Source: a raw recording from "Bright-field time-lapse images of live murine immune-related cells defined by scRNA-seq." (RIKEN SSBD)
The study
The depositors filmed single live mouse cells in bright field, then isolated each with an automated cell picker and profiled it by single-cell RNA sequencing, which gave its type. One set covers three cell lines (T cell, leukemia, hematopoietic progenitor), the other primary blood mononuclear cells (CD4+ T, CD8+ T and B cells).

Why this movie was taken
It is one of many recordings pairing a cell's appearance over time with its sequencing-defined type; it was not chosen for a particular event. This cell was typed as the hematopoietic progenitor line; the lines were imaged as a mixture (inferred from the file name). Label-free greyscale transmitted light, Nikon Ti2-E, 20x objective, one focal plane; brightness is optical contrast and depends on focus, not a reporter. 30 frames, 1 min apart, 0 to 29 min. Single panel, 32 x 32 µm crop, enlarged 4x (0.08 µm per pixel as shown; original 0.32 µm), fixed contrast, no frames dropped or averaged. The crop appears re-centred on the cell in each frame (inferred), so travel cannot be read. No treatment or stimulus is recorded; medium, temperature and substrate are unknown.

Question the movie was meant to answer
How do this cell's outline, size and internal bright-field texture look over 29 minutes, and do they change?

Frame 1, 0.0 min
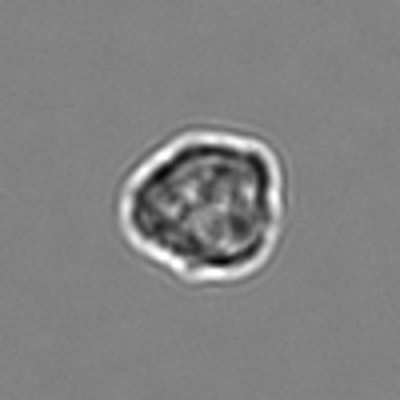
This is a single mouse hematopoietic progenitor line cell, a suspension-type blood cell whose large nucleus normally fills much of a thin rim of cytoplasm holding mitochondria, vesicles and ribosomes. Beneath the plasma membrane, an actomyosin cortex sets the shape: its tension rounds the cell, while local actin growth or weakened membrane-cortex attachment lets the edge ruffle or bleb. In other leukocytes and progenitors this cortex remodels within seconds to minutes, so one frame per minute should catch slower shape changes but miss parts of fast ones. With no recorded stimulus, the movie probes the cell's baseline behaviour, to be paired with its transcriptome.

At the start the cell looks intact and probably alive, with a continuous, strongly refracting border and a body about 11 to 12 µm across. Its cortex is not evenly tensed: the outline is a rounded polygon, with flatter flanks, blunt corners and a small notch on the lower margin, which could be the edge of a shallow protrusion or fold. No long pseudopod, detached bleb or division furrow is visible. The interior is coarsely mottled, probably by overlapping nucleus and organelles; without a label or other focal planes, I cannot assign the patches or place the nuclear boundary.

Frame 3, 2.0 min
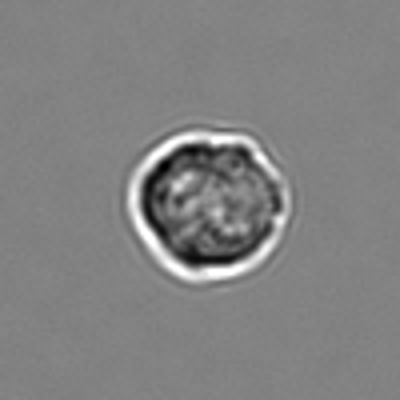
The cell is remodelling its surface within a minute, without a clear change in size. Its angular outline becomes a broader oval at 1 min, then a rounder body by 2 min. The lower notch is still present as a narrow cleft at 1 min but has smoothed out by 2 min, while new shallow indentations bound a low bulge on the opposite upper flank. Actomyosin tension is probably being redistributed around the cortex, pulling one region smooth while another yields; the bulge could be a small bleb or a ruffle, and one frame cannot separate them.

The interior mottling rearranges just as fast: a compact dark spot, perhaps a vesicle or granule, stands out at 1 min and cannot be traced with confidence to 2 min. Organelles may be shifting as the cortex deforms, but a loosely attached cell rolling, or moving through focus, would also change both texture and outline. The border stays continuous, with no sign of lysis or division.

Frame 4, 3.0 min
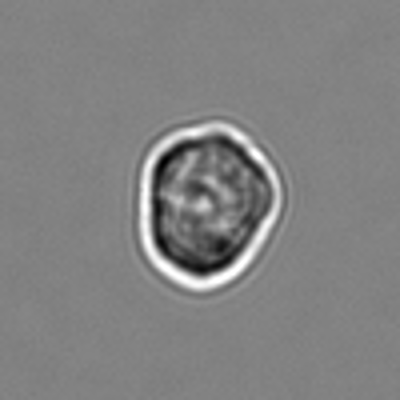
The progenitor has gone from nearly round to elongated within a minute: its long axis now runs roughly across the previous one, with length about 1.2 times width, while its projected area stays about the same. That fits redistribution of a fixed volume better than swelling or shrinkage. One flank has straightened and the opposite side has drawn out into a blunt corner, as expected if cortical tension is uneven, although a flattened cell rolling over could present a similar new profile.

The sharp indentations of 2 min have softened to shallow dips, and the upper bulge has merged into a blunt corner instead of growing into a protrusion. A small bleb being retracted by the refilled actin cortex, or a ruffle folding back, would both do this. The interior is reordered too, with a bright patch beside a dark arc near the centre; these cannot be matched confidently to earlier organelles. No sustained front has formed, so this is not yet evidence of polarised crawling.

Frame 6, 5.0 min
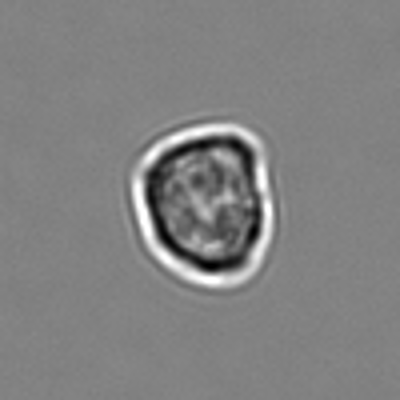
The progenitor keeps reshaping without holding a polarity: its cortex relaxes the angular outline of 3 min into a smooth, tilted oval by 4 min, then forms new corners by 5 min. At 4 min only a slight dent remains on the lower flank, as if tension had briefly evened out around the cell. A minute later one flank is flattened and faintly pinched, with a blunt shoulder on the opposite side. Local actomyosin contraction against a yielding neighbouring region would explain this, although rolling of an irregular cell remains possible. Corners that vanish within a minute argue against a stable leading edge.

Projected area is about 7% smaller in the oval and back to its 3 min value at 5 min; so quick a recovery suits a change in height, tilt or focus better than loss and regain of volume. The broader dark margin at 5 min probably reflects a change in cell height or focus, so it is not evidence of a thicker cortex. That same change may explain the new forked bright pattern inside, which cannot be assigned to nucleus or organelles.

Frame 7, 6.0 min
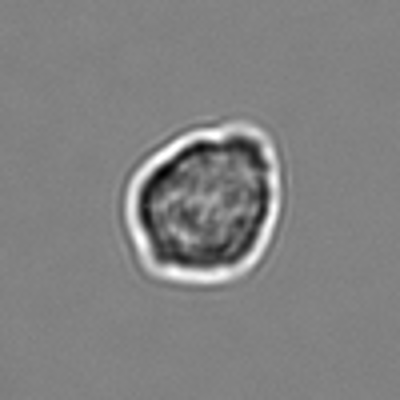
The progenitor has pushed out a low, rounded bulge, roughly 4 µm across its base, where there was only a blunt corner at 5 min. A shallow notch marks one side of its base and a break in the dark margin the other, so this patch of cortex is yielding between firmer neighbours. A small bleb, with cytoplasm pressed into a patch where the cortex is weak or detached, would give this shape, but an actin-driven ruffle seen edge-on could too.

The pinched flank beside the bulge has relaxed outward and a new corner has formed on the opposite lower side, so the cell has lengthened by 1.5 to 2 µm along the axis through the bulge and this corner, while narrowing across it. The gain in projected area, about 6%, could come from flattening or a focus shift, and does not establish swelling. The forked interior pattern has given way to finer mottling and the dark margin has thinned, supporting the earlier reading that both depended on cell height, orientation or focus.

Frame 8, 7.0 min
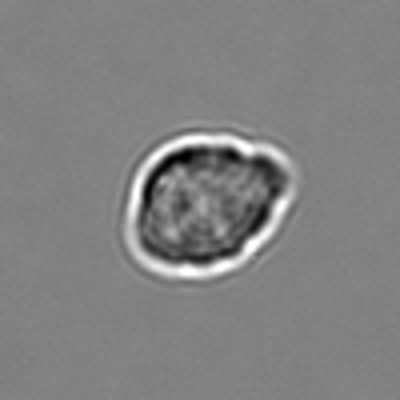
The progenitor has kept its bulge for a second frame and drawn it into a blunt, tapered protrusion reaching roughly 2 µm beyond the body, so this patch of cortex is still yielding rather than being pulled back. The notch at one side of its base has deepened and the flank on the other side has flattened, giving it a short neck, while the rest of the outline has rounded. Firm cortex probably squeezes cytoplasm into this weaker sector. The tapered tip favours an actin-supported ruffle or small pseudopod slightly over a smooth bleb, but doesn't settle it.

The whole cell is probably turning as it deforms, as a loosely attached cell could. The protrusion lies about 30° further round, the opposite corner has swung about 20° the same way, and the internal mottling best matches its earlier pattern after a turn of about 30° in that sense. The protrusion shows little of the body's mottling, suggesting few large organelles there, though its fainter tip may be thin or out of focus. Projected area shows no clear gain, so swelling isn't needed.

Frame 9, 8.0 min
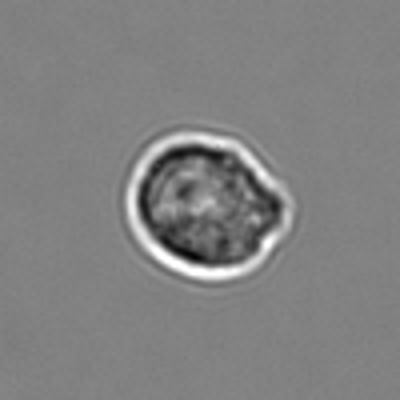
The progenitor still carries a single blunt protrusion for a third frame, but the whole cell is turning and the base is being remodelled. The protrusion sits almost 30° further round, and the internal mottling has turned by about the same angle in the same sense, so its travel needs no wave passing through the cortex. It is also being drawn in slightly: the cell is about 1 µm shorter along the protrusion's axis, and the rest of the outline has smoothed into an even arc.

Turning alone does not explain the base. The flank that was notched at 7 min is now straight, while the opposite shoulder, nearly straight before, is cut by a sharp cleft. In-plane turning would have carried the old notch along with the protrusion, so the cortex has probably re-tightened on one side and yielded on the other, though a ruffle folding over remains possible. In other cells a bleb expands for 10 to 30 s and is drawn back over 1 to 2 min (PMC4632591), so persistence beyond two minutes weakens, without excluding, the simple-bleb reading.

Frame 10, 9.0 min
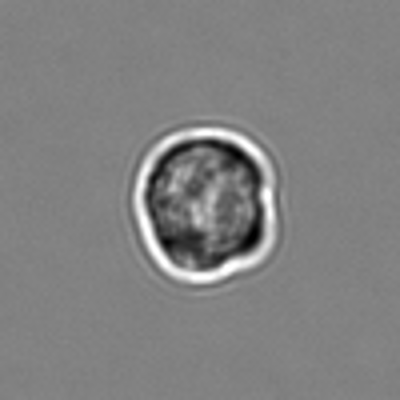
The progenitor is pulling its protrusion back in and, at the same time, probably still turning. The necked projection has become a low, broad corner that barely rises above the body, with shallow indentations at either side of its base. The cell has lost about 2 µm along its former long axis and is more compact, yet its projected area is nearly unchanged, as expected if contracting cortex returns cytoplasm to the body.

The corner has moved about 40° on in the same sense as before, with the cleft beside it and a dark stretch of the opposite margin following. The interior has rearranged too much to fix the angle as well as in the previous minutes. Turning alone cannot shorten the protrusion or widen its base, so the cortex is remodelling too, unless the cell has also tipped out of plane. Retraction after roughly three minutes, with no advancing front, fits a transient pseudopod or ruffle, or a long-lived bleb.

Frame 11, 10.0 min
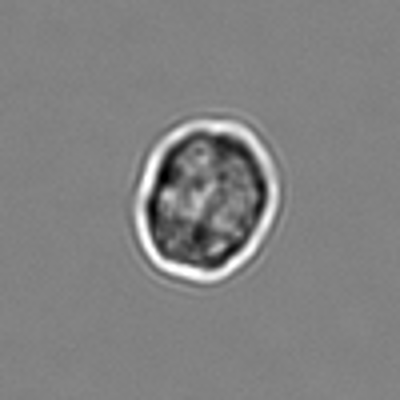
The progenitor has finished taking back its protrusion: the low corner and both indentations beside it are gone, leaving a nearly straight flank, so the episode lasted about four minutes from first bulge to smooth edge. Meanwhile the cell has drawn out into a tilted oval, roughly 1.2 times longer than wide, with little change in projected area. Recovered cortical tension probably returned cytoplasm from the corner to the body, where it redistributed along the new long axis.

The cortex is still uneven, with a slight dip at the upper end and a flattened stretch beside a new blunt lower corner. That corner could be the old one carried round, but a central bright patch and the dark patch below it stay roughly in place, if they are the same structures. This favours local reshaping over another large in-plane turn, though tipping out of plane remains possible and could also explain the finer mottling. No lasting front has replaced the protrusion.

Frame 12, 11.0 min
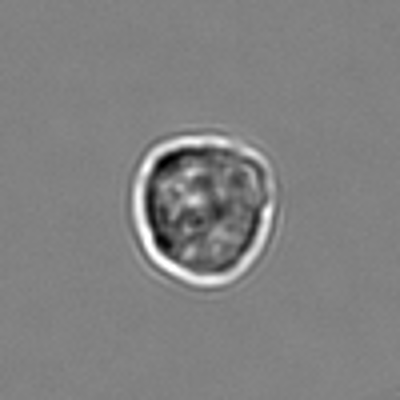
The progenitor has begun another local surface deformation just after taking back its first protrusion. A low dome about 5 µm across its base now occupies the upper flank, which was smooth at 10 min, ending at a sharp step on its lower side and a weaker break above. The rest of the cell has shortened by about 1 µm into a rounder body, as if renewed cortical contraction were driving cytoplasm into this weaker patch.

The dome's margin is thinner and fainter than the rest, and a curved line runs about 1 µm inside it. In other cells, a fresh bleb lifts membrane off the cortex and can briefly leave the old cortex beneath it, so a bleb is more plausible here than for the tapered protrusion at 7 min. A ruffle folded over the body, or a lobe out of focus, could look similar. Projected area falls slightly, but rounding upward could explain that without volume loss. Interior patches cannot be matched well enough to judge turning.

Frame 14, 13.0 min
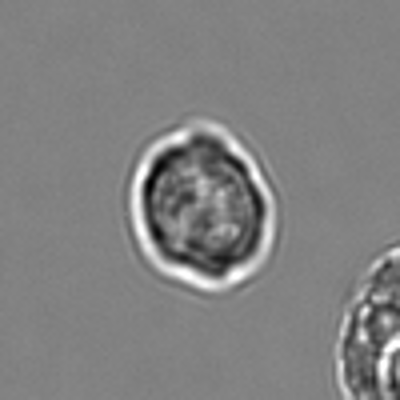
The progenitor has withdrawn the dome of 11 min and pushed out another lobe 50 to 60° further round. By 12 min the old site is smooth and the body nearly circular, apart from a faint cap about 2.5 µm wide, with dark material funnelling toward its base. The dome's loss within two minutes supports the bleb reading. The clear, thin-looking cap also resembles a young bleb, formed where tensed cortex has a weak spot, although a small ruffle remains possible.

By 13 min the lobe has broadened to about 4 µm and gained a refracting border and darker contents, probably because cytoplasm has entered it and a cortex may be reassembling. The body lengthens to about 13.5 µm, with a corner and crease-like lines opposite, suggesting wider cortical buckling. Projected area rises by roughly a tenth, which flattening or tipping could produce without swelling.

Another cell comes into view at 12 min, about 8 µm from the progenitor, and is about 7 µm away at 13 min; re-centring hides which one moved. No contact is visible, so contact cannot explain the new lobe.

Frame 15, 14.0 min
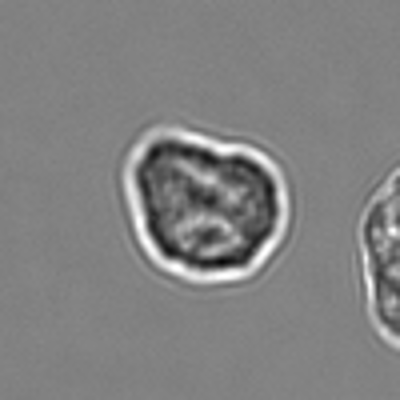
The progenitor is absorbing its lobe into a broad corner while the cortex beside it draws inward. The lobe's neck is gone: it has widened from about 4 to roughly 6 µm, with a continuous refracting border, as expected if cytoplasm flowed in and a cortex formed beneath the membrane. Next to it, a shallow dip has deepened into a notch, suggesting local contraction or a fold between two yielding sectors.

The lobe has shifted about 40° round the cell, the dip nearly 50° and the opposite corner only about 20°, all in the same sense. A rigid turn would carry them equally and take the interior along, but the mottling shows no matching turn, unlike at 7 and 8 min. The cortex has therefore probably reshaped sector by sector, although tipping out of plane could also scramble the interior. A bright arch around a dark area has no clear precursor, so it may be an organelle brought into focus by tipping.

Projected area rises only slightly, so swelling is unlikely. The neighbour is now about 6 µm away, without contact, and the lobe points away from it.

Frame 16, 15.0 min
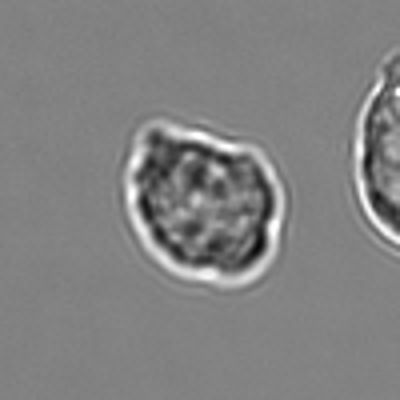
The progenitor is yielding at two nearly opposite sites. The broad corner that I thought was being absorbed at 14 min has instead sharpened into a narrow tip with dark, granular contents, so that retraction did not run to completion. Across the cell, a low bulge about 6 µm wide has formed between two new notches, with a continuous refracting border and a thick dark margin on one side. Cortical contraction at the notches probably lets cytoplasm push out the weaker stretch between them. The smooth bulge suits a broad bleb and the tapered tip an actin-supported ruffle, but neither is settled.

The corner and the upper dip have barely changed their bearing, so the outline is not turning and local reshaping dominates. Coarse patches inside, however, appear to have swung about 20°, as if contents can shift relative to the surface; a slight tilt could mimic this. The bright internal arch has dissolved into small spots, supporting a focus or tipping effect over a stable organelle. The body is slightly longer and narrower, with no clear change in area. The neighbour has shifted relative to the cell but remains about 6 µm away.

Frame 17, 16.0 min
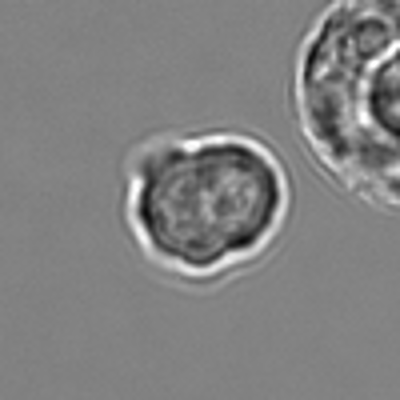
The progenitor's cortex has yielded again at the upper corner. The narrow, granular tip of 15 min is replaced by a faint cap about 4 to 5 µm wide, and the strongly refracting border breaks off on either side of it. Dark material tapers into its base, as in the young lobe at 12 min. This fits membrane freshly lifted from a weak cortex, with little cytoplasm inside yet, so a bleb is now likelier here than the ruffle I leaned toward at 15 min. A thin ruffle or a lobe tilted out of focus could look similar.

Across the cell, the broad bulge has shrunk to a blunt nub about 3 µm wide, and the dip beside the corner has smoothed out. The nub lies roughly 35° from the old bulge, while the cap shifted slightly in the opposite sense, so rigid in-plane turning cannot explain both. Cortical tension has probably redistributed locally.

The body is rounder and its strongly refracting outline encloses about a tenth less area, partly because the pale cap lies outside it; with a softer image too, this does not establish volume loss. The much larger neighbour is now about 2.5 to 3 µm away, still without visible contact, and the cap faces away from it.

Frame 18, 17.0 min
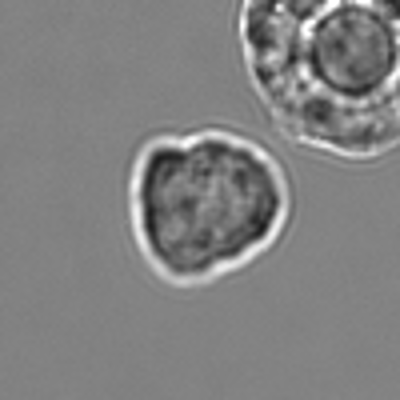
The progenitor has filled the faint cap within a minute, turning it into a broad corner with dark contents and an unbroken refracting border. A notch still marks one side of its base. This is the second clear cap to mature this way, after the one at 12 to 13 min, which strengthens the bleb reading: cytoplasm probably flowed in and a new cortex began assembling, although a lobe tipping back into focus would look similar.

Across the cell, the nub has widened into a blunt corner and shifted slightly round, while the flank beside it has flattened. The body is about 1 µm broader between these corners, giving a triangular outline; flattening could explain the small gain in area. Interior patches have rearranged beyond tracing.

The neighbour has moved about 6 µm relative to the progenitor, mostly past it, leaving a 1.5 to 2 µm gap without visible contact. Its round body, about 7 µm across, travels with it and could be a vacuole, a nucleus or an engulfed or overlying cell.

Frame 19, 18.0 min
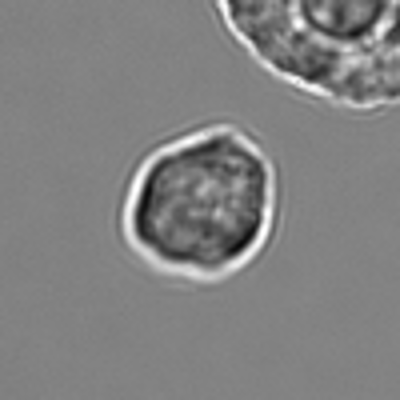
The progenitor has taken up the filled corner and smoothed its notch, while drawing the neighbouring upper margin into a new blunt peak. The triangular outline has become a rounded polygon about 12 to 12.5 µm across, with no clear change in area. Recovered cortical tension probably returned cytoplasm from the old corner to the body. The peak has straight sides and a fainter apex above dark wedges, which suits a small actin-supported ruffle or a bleb just starting.

A turn of about 65 to 75° would roughly align several corners, but the thick dark margins stay on much the same sides, so local reshaping looks likelier. The finer interior spots cannot be traced well enough to decide.

The neighbour has drawn away relative to the progenitor, widening the gap to about 4 to 5 µm without visible contact. The peak faces roughly toward it, unlike the caps at 13 and 16 min, but one frame does not establish a response.

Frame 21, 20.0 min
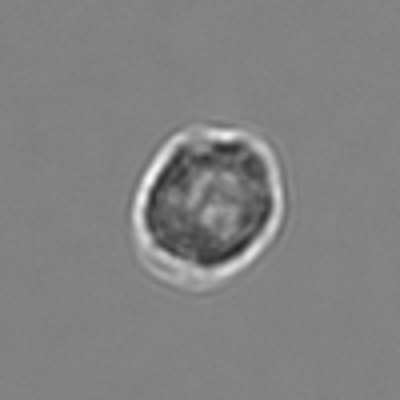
The progenitor has broadened one yielding site and opened another almost opposite it. By 19 min tension has evened out around most of the cortex: corners and the lower notch have smoothed into an oval, while the peak has become a low dome about 6 µm wide, with a fainter border and a step at one end. A broad bleb now fits better than the ruffle considered at 18 min.

By 20 min the step has gone and a dark-filled shoulder remains, as if cytoplasm and cortex had recovered there, but a pale break about 2 µm wide has opened in the border beside it. On the opposite lower flank, smooth a minute earlier, a faint crescent about 7 µm wide has lifted over a still-visible inner border. As at 11 min, this suggests membrane detached from the cortex beneath, although a thin or out-of-focus ruffle could look similar.

The thinner dark margin and coarser interior probably reflect height or focus, and the body shows no clear volume change. The neighbour was about 10 µm away at 19 min and has left the crop by 20 min, so its close presence isn't needed for new bulges.

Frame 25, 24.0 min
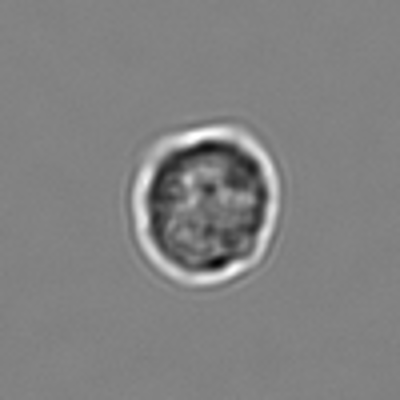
The progenitor passes through a burst of yielding at three sites, a brief reset to a sphere-like shape, and then renewed yielding. At 21 min the lower crescent has deepened, its outer border brighter and the inner line fading. This strengthens the bleb reading: in other cells, the old cortex breaks down as a new one forms under the lifted membrane (PMC12699424). The upper shoulder has also swollen into a thin-bordered dome with sparse, fine texture, and beside it a pale cap 4 to 5 µm wide interrupts the border, with a dark wedge at its base as in the caps of 12 and 16 min.

By 22 min all three bulges are gone and an even border surrounds a nearly circular body about 12 µm across, the roundest outline so far, so tension has probably recovered around the whole cortex. The slightly smaller outline could reflect rounding upward without volume loss.

That uniformity appears in one frame only, so it lasts less than two minutes. At 23 min the upper border is faint and broad, and a pale lobe about 4 µm wide sits beside a narrow cleft at the lower end, in a softer image. By 24 min the border has firmed, leaving a shallow dip and blunt corner near the lobe's site. No sustained front forms, and the sharper interior at 24 min may be partly a focus effect.

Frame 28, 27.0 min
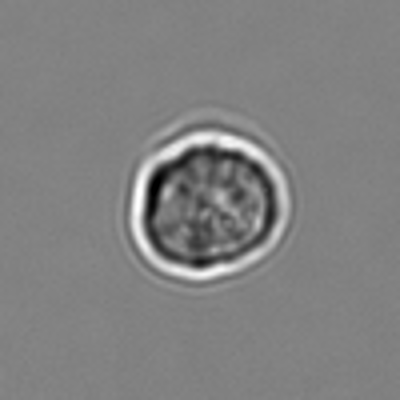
The progenitor fills and withdraws lower protrusions while starting a new, thinner one at its upper margin. At 25 min the blunt lower corner has become a broad shoulder with dark, finely textured contents, probably cytoplasm pushed into a yielding sector. By 26 min the lowest point of the cell has drawn into a tapered corner, with a straight flank on one side and a shallow dip on the other. A minute later it is gone, and the cell has shortened by about 1 µm and become slightly wider, consistent with contraction returning cytoplasm at nearly constant volume.

A faint crescent appears over the upper border at 26 min and by 27 min spans about 8 to 10 µm, standing 1 to 1.5 µm out. The firm border persists beneath it, as when membrane lifts off cortex. Unlike the caps at 12 and 16 min, it has not filled within a minute, so a thin ruffle is equally plausible here.

The ringed dark spot at 25 min could be a vesicle, but it cannot be followed; the finer texture at 27 min may reflect focus.

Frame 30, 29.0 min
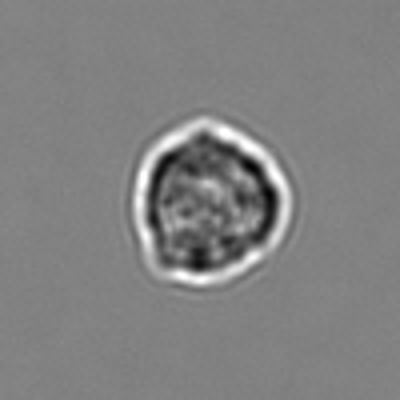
The progenitor resolves its upper crescent, briefly evens its cortex, then yields at several sites again. By 28 min the crescent is gone, and a single blunt upper corner with an unbroken border interrupts an otherwise smooth outline. Cytoplasm and new cortex may have filled part of a bleb while tension drew in the rest, but a ruffle folding back remains possible.

By 29 min the upper corner is a sharper peak, the lower flank has a new corner about 3 µm wide with a fainter border, and one side bulges bluntly. Length rises by roughly 1 µm to about 13.5 µm; the modest area gain could reflect flattening, so it does not establish swelling. A dark spot near the lower margin persists across both frames, if it is one structure, arguing against a large in-plane turn.

Over 29 minutes, the cell has kept roughly its starting size while its outline and texture changed repeatedly, without sustained polarity, division or lysis.

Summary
This hematopoietic progenitor line cell behaves as a tensed actomyosin shell around incompressible contents: where cortex weakens or actin grows, the surface yields, and elsewhere tension restores it. That mechanism is inferred from shape, since nothing is labelled.

From 0 to 5 min the cell shifted between angular, round and oval outlines. At 6 min it pushed out a bulge, tapered by 7 min, that was fully withdrawn by 10 min. From 6 to 8 min the interior and the protrusion turned together by about 60°, so the whole cell probably rotated, and perhaps went on doing so to 9 min. Briefer events followed: a dome at 11 min was gone by 12 min, and faint caps at 12 and 16 min became dark-filled lobes or corners a minute later, as blebs do when cytoplasm enters. At 14 min the corners shifted unequally and without the interior, which suggests reshaping more than rotation. Opposite sites yielded at 15 and 20 min, and three sites at 21 min. At 22 min the cell was almost evenly round, then deformed again, with a thin upper crescent at 26-27 min and several corners at 29 min. A larger neighbour was in view from 12 to 19 min and came within about 2 µm at 17 min, without visible contact.

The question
The movie answers clearly for outline, and partly for size and texture. The outline changes within single minutes and never settles into a lasting front: compare the polygon at 0 min, protrusion at 7 min, lobe at 13 min, triangle at 17 min and peak at 29 min. Two other recordings of this line reshape as fast, whereas one leukemia cell filmed the same way stays round and changes about a third as much per minute, so focus alone is unlikely to create the effect. Projected size has no trend: area varies by about 5% around its mean, equal to a disc 12 to 13 µm across including the refracting border, while the longest axis ranges from about 12.5 to 15 µm. The last frame is slightly larger than the first, but flattening could explain that, and one plane cannot give volume. Interior texture stays mottled while its pattern rearranges; lower contrast around 16 to 23 min comes with a softer border in several frames, so it may be height or focus. Focus, tipping and turning prevent assigning texture to organelles. No division or lysis appears.

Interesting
1. Faint caps fill within a minute (12-13, 16-17 min), whereas the protrusion from 6 to 9 min lasts longer and tapers. In other cells blebs expand in 10 to 30 s and retract over 1 to 2 min (PMC4632591), so the cell may use both blebs and actin-driven ruffles. I am moderately confident about blebs, less about ruffles, because protrusion shape need not reveal mechanism (PMC9337749). Membrane and F-actin markers imaged every second, with myosin II or Arp2/3 inhibition, would separate them.

2. Yielding at several sites at once (15, 20-21 min) and the even rounding at 22 min, the most circular frame, could mean tension is coordinated across the whole cortex. Confidence is low, because there is one such reset and rolling could mimic some changes. A myosin reporter in 3D, in many cells, would test whether tension pulses recur.

3. The neighbour contains a round body about 7 µm across, clear at 17 min, which could be a vacuole, nucleus or engulfed or overlying cell. Its presence is certain but its identity is not. Nuclear and membrane dyes with z-stacks would decide, and matter because engulfment could mix transcripts in that cell's profile.

